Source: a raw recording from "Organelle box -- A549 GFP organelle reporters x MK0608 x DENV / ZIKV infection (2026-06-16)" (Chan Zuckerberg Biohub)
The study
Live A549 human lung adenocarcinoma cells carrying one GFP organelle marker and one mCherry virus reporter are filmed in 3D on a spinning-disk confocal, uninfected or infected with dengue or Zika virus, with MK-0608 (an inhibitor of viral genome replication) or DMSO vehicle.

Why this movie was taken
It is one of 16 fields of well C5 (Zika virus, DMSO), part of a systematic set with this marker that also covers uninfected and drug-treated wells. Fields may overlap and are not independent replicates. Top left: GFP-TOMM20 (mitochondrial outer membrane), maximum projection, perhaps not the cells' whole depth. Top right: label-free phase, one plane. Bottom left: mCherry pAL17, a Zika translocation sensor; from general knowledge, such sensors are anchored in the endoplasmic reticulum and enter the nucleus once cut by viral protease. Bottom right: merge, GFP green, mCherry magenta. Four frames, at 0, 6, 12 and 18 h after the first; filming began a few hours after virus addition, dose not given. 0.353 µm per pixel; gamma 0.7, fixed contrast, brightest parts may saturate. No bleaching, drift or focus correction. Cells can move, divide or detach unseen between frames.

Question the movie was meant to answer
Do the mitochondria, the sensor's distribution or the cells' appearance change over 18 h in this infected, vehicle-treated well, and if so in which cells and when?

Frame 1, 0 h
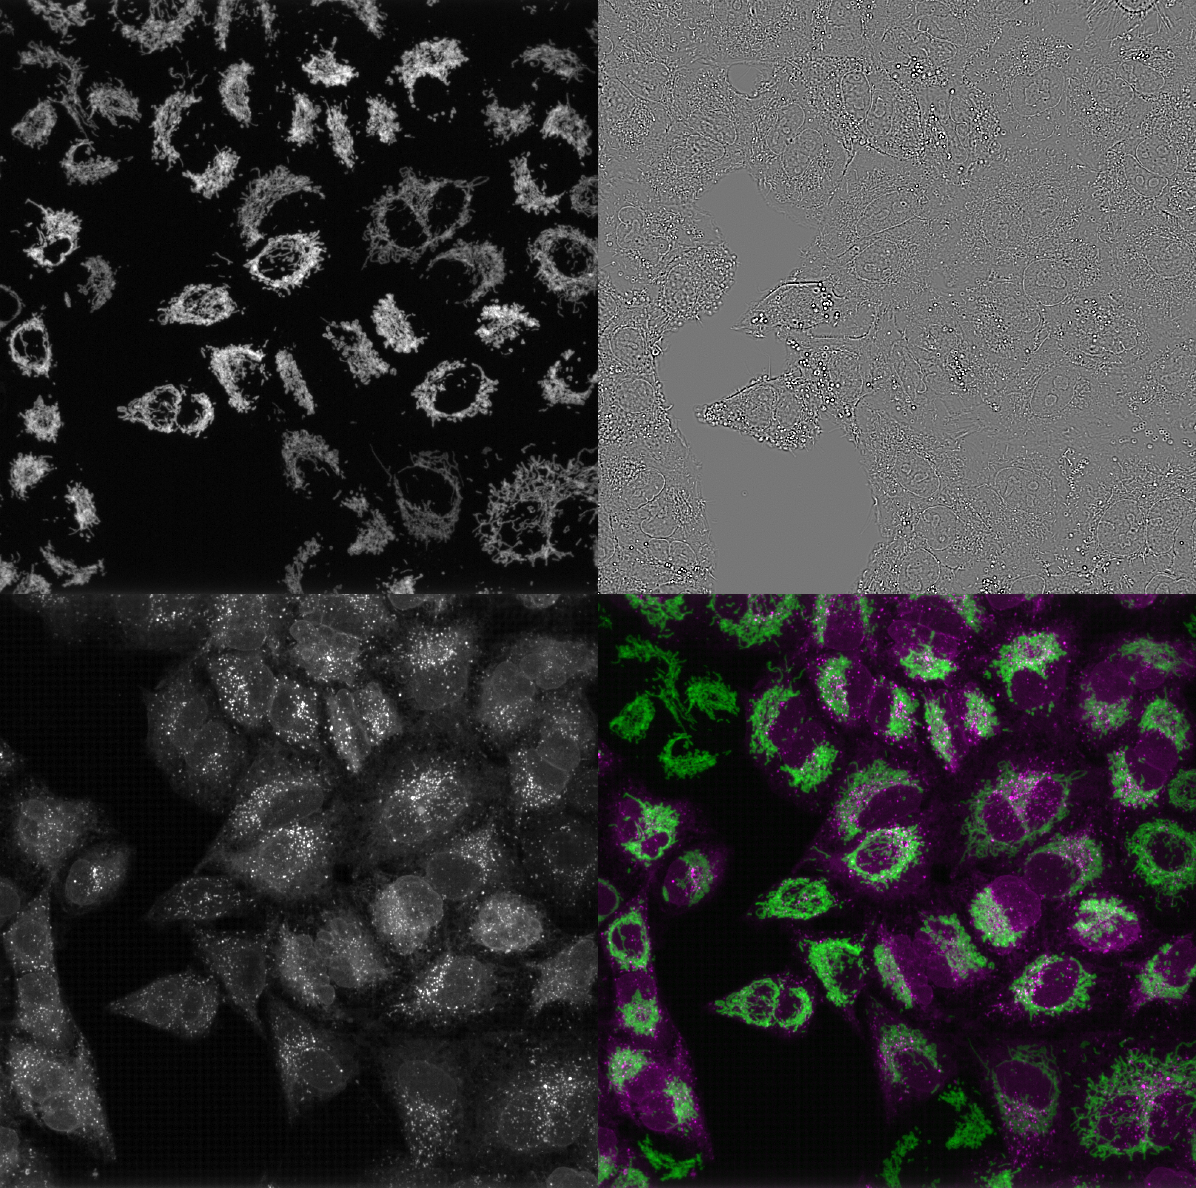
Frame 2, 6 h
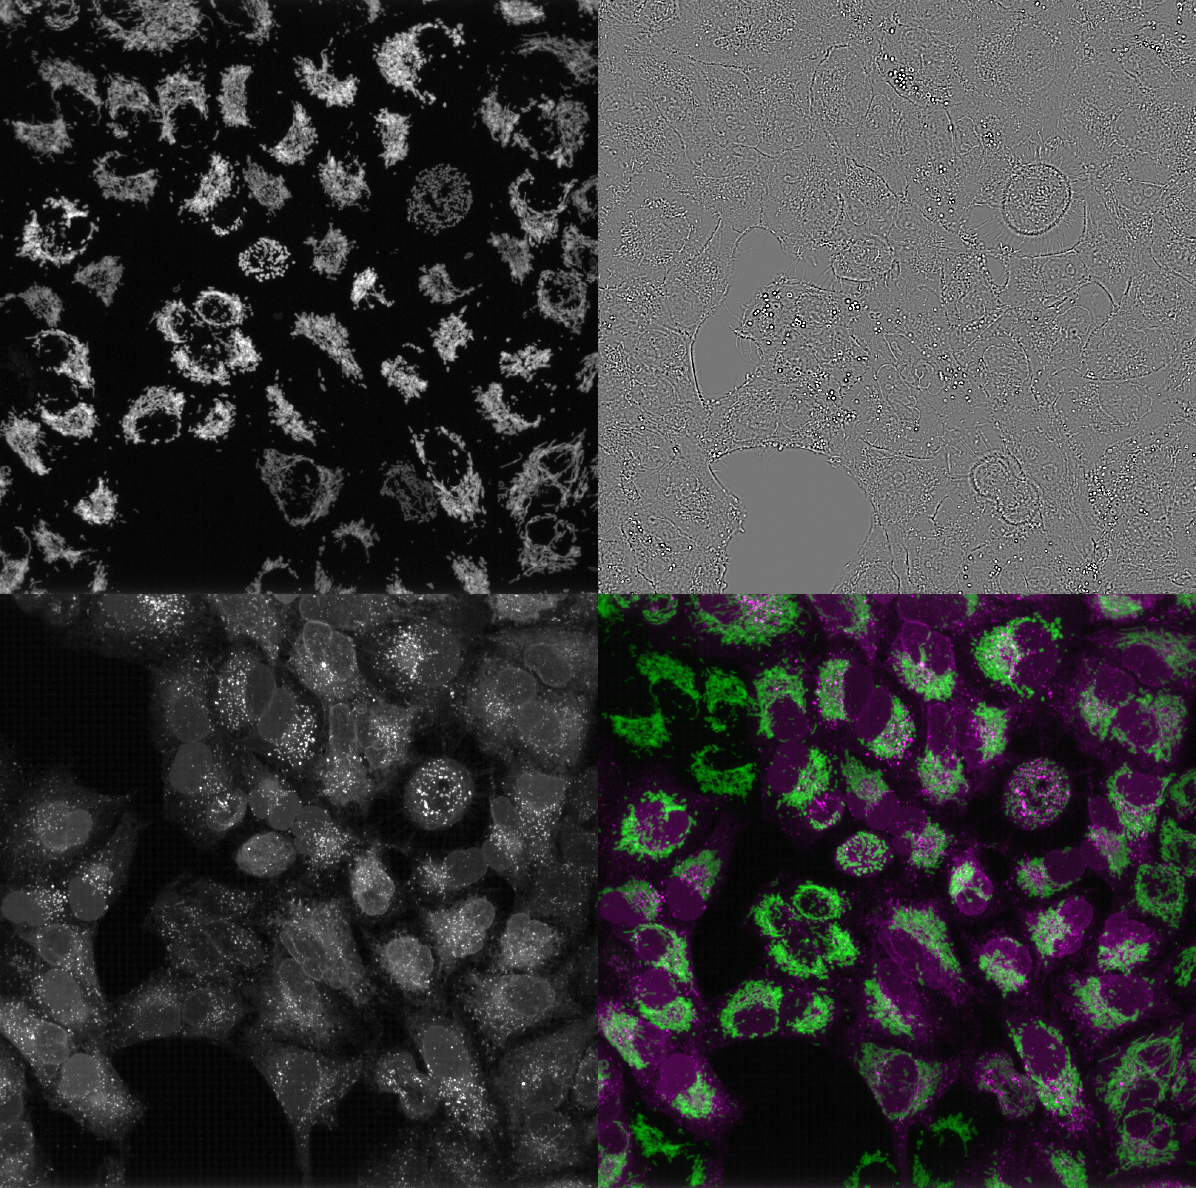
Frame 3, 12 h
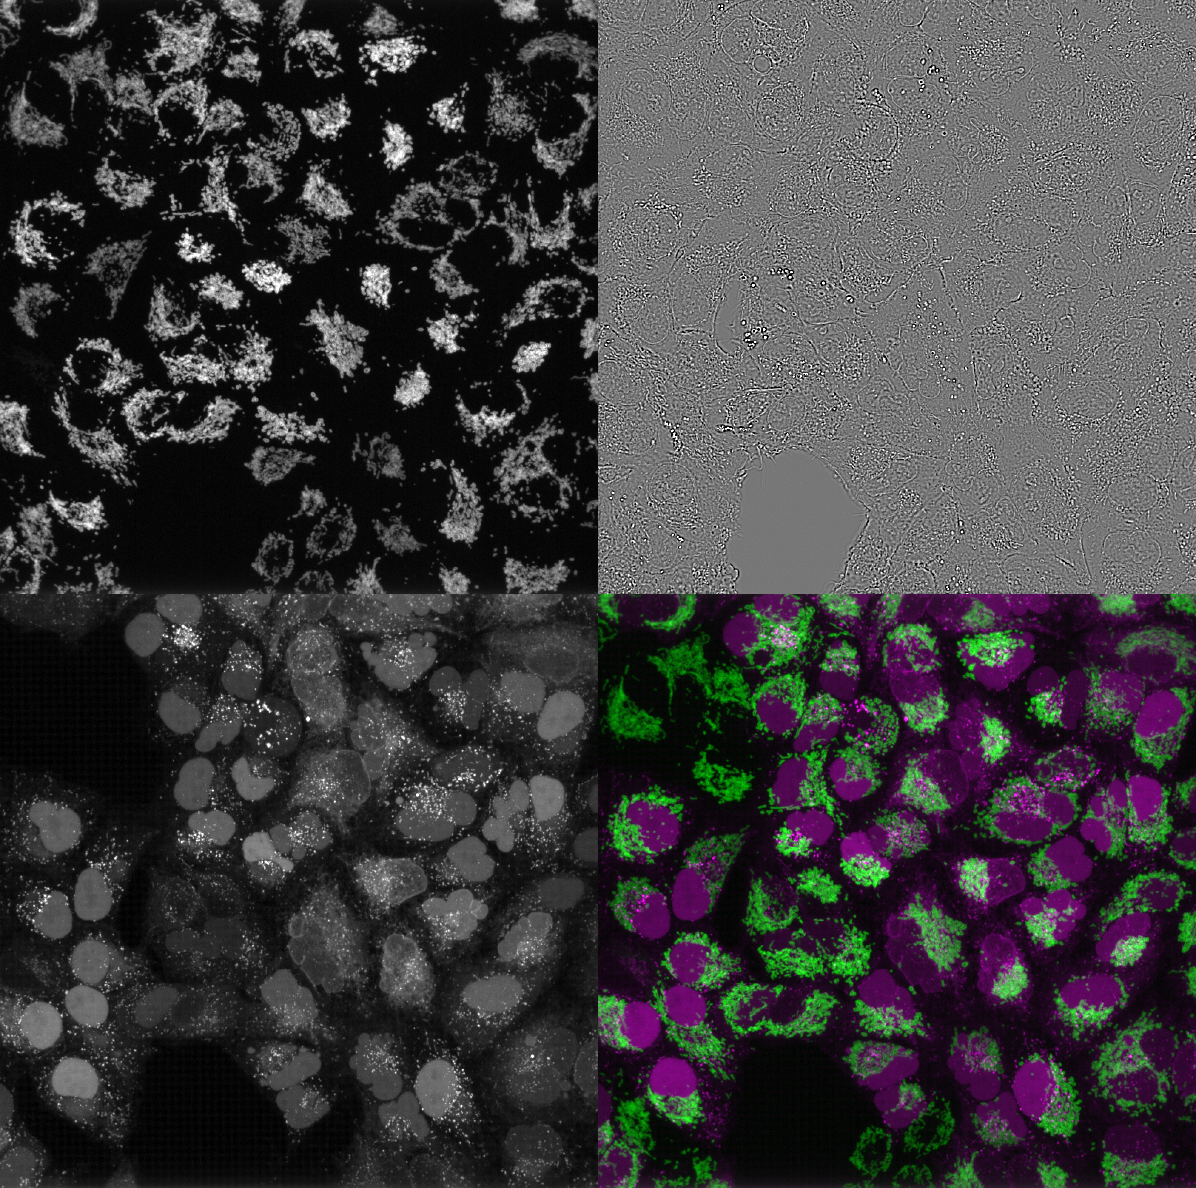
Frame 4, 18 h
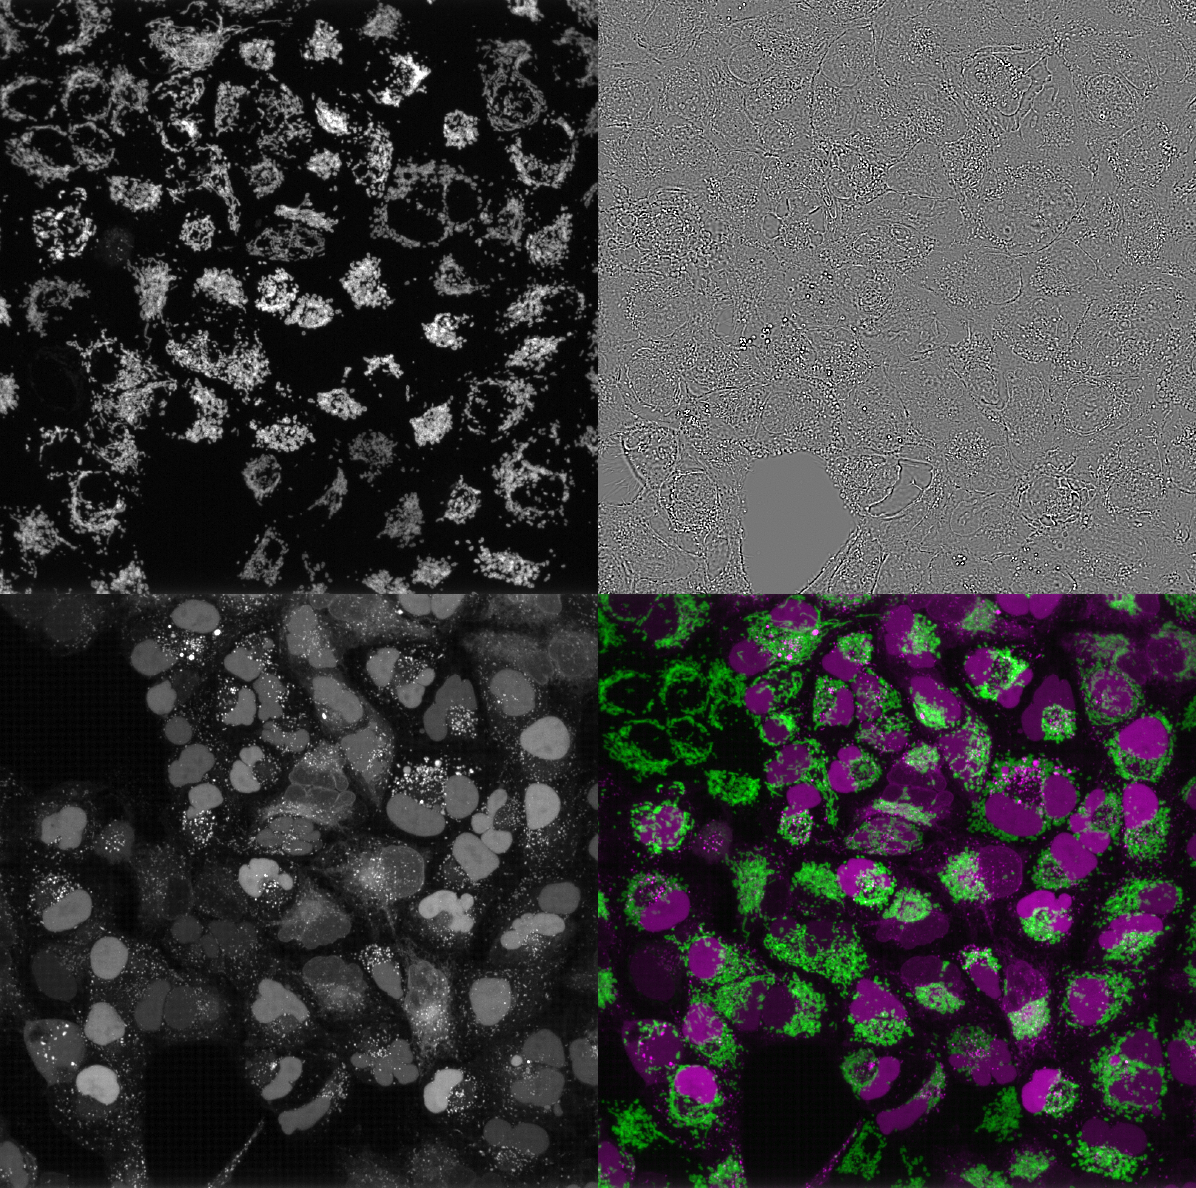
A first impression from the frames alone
Nuclei hollow into crescents, some nearly ring-shaped, with a compact ball of mitochondria in the hollow. Frames: at 12 h, and more at 18 h, many pAL17-filled nuclei are crescents or horseshoes, and TOMM20-marked mitochondria are packed in the concavity. In a few cells near the centre and upper right at 18 h, the nucleus seems to surround the clump almost completely. At 0 h mitochondria mostly ring the nucleus or cap a smooth side, although some nuclei are already lobed. Established: Zika remodels the ER into juxtanuclear replication compartments. Inference: a stiff compartment, perhaps centred on the centrosome and caged by cytoskeleton, may indent the nucleus and hold mitochondria in or around it. The near-ring shapes would mean strong deformation or lamina weakening, not simple crowding. Maximum projection could also make mitochondria lying above an intact nucleus look enclosed, and the filled sensor makes nuclear outlines easier to see late than early.

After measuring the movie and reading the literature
Mitochondria nestle in dented nuclei in Zika cells
In a minority of Zika-infected lung cells mitochondria sit in a deep dent in the nucleus (11 of 77 measured nuclei at 18 h), as earlier Zika studies lead one to expect, but dented nuclei also occur without infection and with the antiviral drug, so an effect of the virus is not shown here, and no nucleus was seen to form a ring.

An effect of the virus on nuclear shape is not shown here. Unfilled nuclei in the uninfected field could not be outlined, so that comparison is missing. The comparison with drug came out against it: deep notches in 4 of 15 filled nuclei with MK-0608 and in 11 of 77 without at 18 h. So did time: over three fields of the infected well they went from 14 of 69 at 12 h to 11 of 77 at 18 h. Only the main movie rose, from 1 of 24 to 7 of 33. Solidity was unrelated to sensor brightness. Lobed or notched nuclei with mitochondria against them were already present at 0 h and in the uninfected field.

The shapes themselves are real. At 18 h several sensor-filled nuclei are C-shaped or split into lobes, with mitochondria in the notch. In enlarged examples the notch often holds a rounded area, weak in diffuse sensor but rich in puncta, with mitochondria inside or round its edge. Mitochondrial signal was higher in the deep notch than around the rest of the nucleus in 10 of 11 C5 nuclei at 18 h, but in 9 of 14 at 12 h and 2 of 4 with drug. Since the sensor is missing from the notch, projection alone does not make the open notches; it could make a hollow look closed, and none of eight enlarged nuclei was a ring.

In 37 matched nuclei the median shape change was negligible and area fell 12%. A few folded strongly, one from solidity 0.93 to 0.81. Across whole fields the mitochondria became less densely packed in infected cells, not more.

The explanation I prefer, at little over even odds, rests mainly on published work. A549 cells include many lobed nuclei, and in some infected cells the Zika replication compartment may occupy and deepen a notch and gather mitochondria. Zika-infected cells are reported to show a concave, bean-like nucleus next to a toroidal or spherical viroplasm (PMC8699624). In A549 cells Zika and West Nile replication vesicles collect beside the nucleus in a vimentin cage and, with West Nile virus, most mitochondria condense there (PMC13288479). Lobing of the cell line alone is the main rival.

The record has no paper. Little is left as new. That already notched nuclei fold further held in 7 of 7 nuclei of the main movie and 3 of 7 elsewhere, without matched controls. Nuclear outlines from a DNA or virtual stain and z-stacks, compared across wells, would decide.

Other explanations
1. Pre-existing A549 nuclear lobing, made visible when the sensor fills the nucleus, with no viral shape effect: about 35%. For: lobed nuclei with mitochondria alongside at 0 h and uninfected; deep concavities in 4/15 drug-well nuclei; no brightness, drug or pooled time relation. Against: rounded cleared area in chosen notches, strong deepening of a few nuclei, published precedent.
2. Cell and nuclear shrinkage or early death folding the nucleus: about 5% alone, a plausible contributor. For: 12% area drop. Against: many filled nuclei stay smooth.
3. Projection only (mitochondria above an intact nucleus): under 5% for open notches, because the nuclear sensor itself is missing there. Projection can explain mitochondria drawn over filled nuclei and could make lobes look joined or a hollow look closed.
4. True hole or ring nuclei through lamina weakening: under 3%; 0 of 8 enlarged cells.

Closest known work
Nearest: PMC8699624 (opened by passages): Zika viroplasm beside the nucleus, mostly toroidal, nucleus typically distorted into a concave bean-like shape; Figure 1 and Movie S1 are cited for this. Same: concave nucleus next to a rounded area. Differs: I found no mitochondria passage. Left as new: nothing established; only the live pairing of mitochondria with the notch in one cell, without a viral marker.
PMC13288479 (opened by passages): A549 with Zika or West Nile; replication vesicles cluster asymmetrically at the MTOC, vimentin cage, HDAC6; most mitochondria condense and colocalise with them by 30 h (shown for West Nile). Same cell line and mitochondrial position. Differs: fixed cells; no nuclear shape passage found.
PMC13517270 (opened by passages): NS3 alone builds a compartment-like structure; Zika compartment toroidal round the centrosome, strain dependent. No nuclear deformation passage found.
PMC2593798 (opened by passages): juxtanuclear huntingtin aggregates focally distort the nuclear envelope; similar deformation, no virus.
PMC10766649 (opened by passages): SUN2 and flavivirus cytoskeleton remodelling; no nuclear indentation passage found.
PMC7381349 (opened by passages): organelle reorganisation in Zika; no nuclear shape passage found.
PMC10754076 (not opened): abstract reports live imaging of flavivirus ER clusters converging in perinuclear main compartments, independent of microtubules.

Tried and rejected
First segmentation merged nuclei and picked cytoplasm; replaced by an edge-scored version with hand-curated labels. Automatic outlines of unfilled nuclei in uninfected and 0 h fields were unusable and not counted; these were only inspected. Sensor brightness as predictor of solidity: none. Infected versus drug: no difference in solidity (p=0.81) or depth (p=0.60), and the raw share of deep notches was higher with drug. Rise with time: main movie only. Field-wide mitochondrial compaction: opposite direction in infected fields. Ring nuclei: none on enlargement.

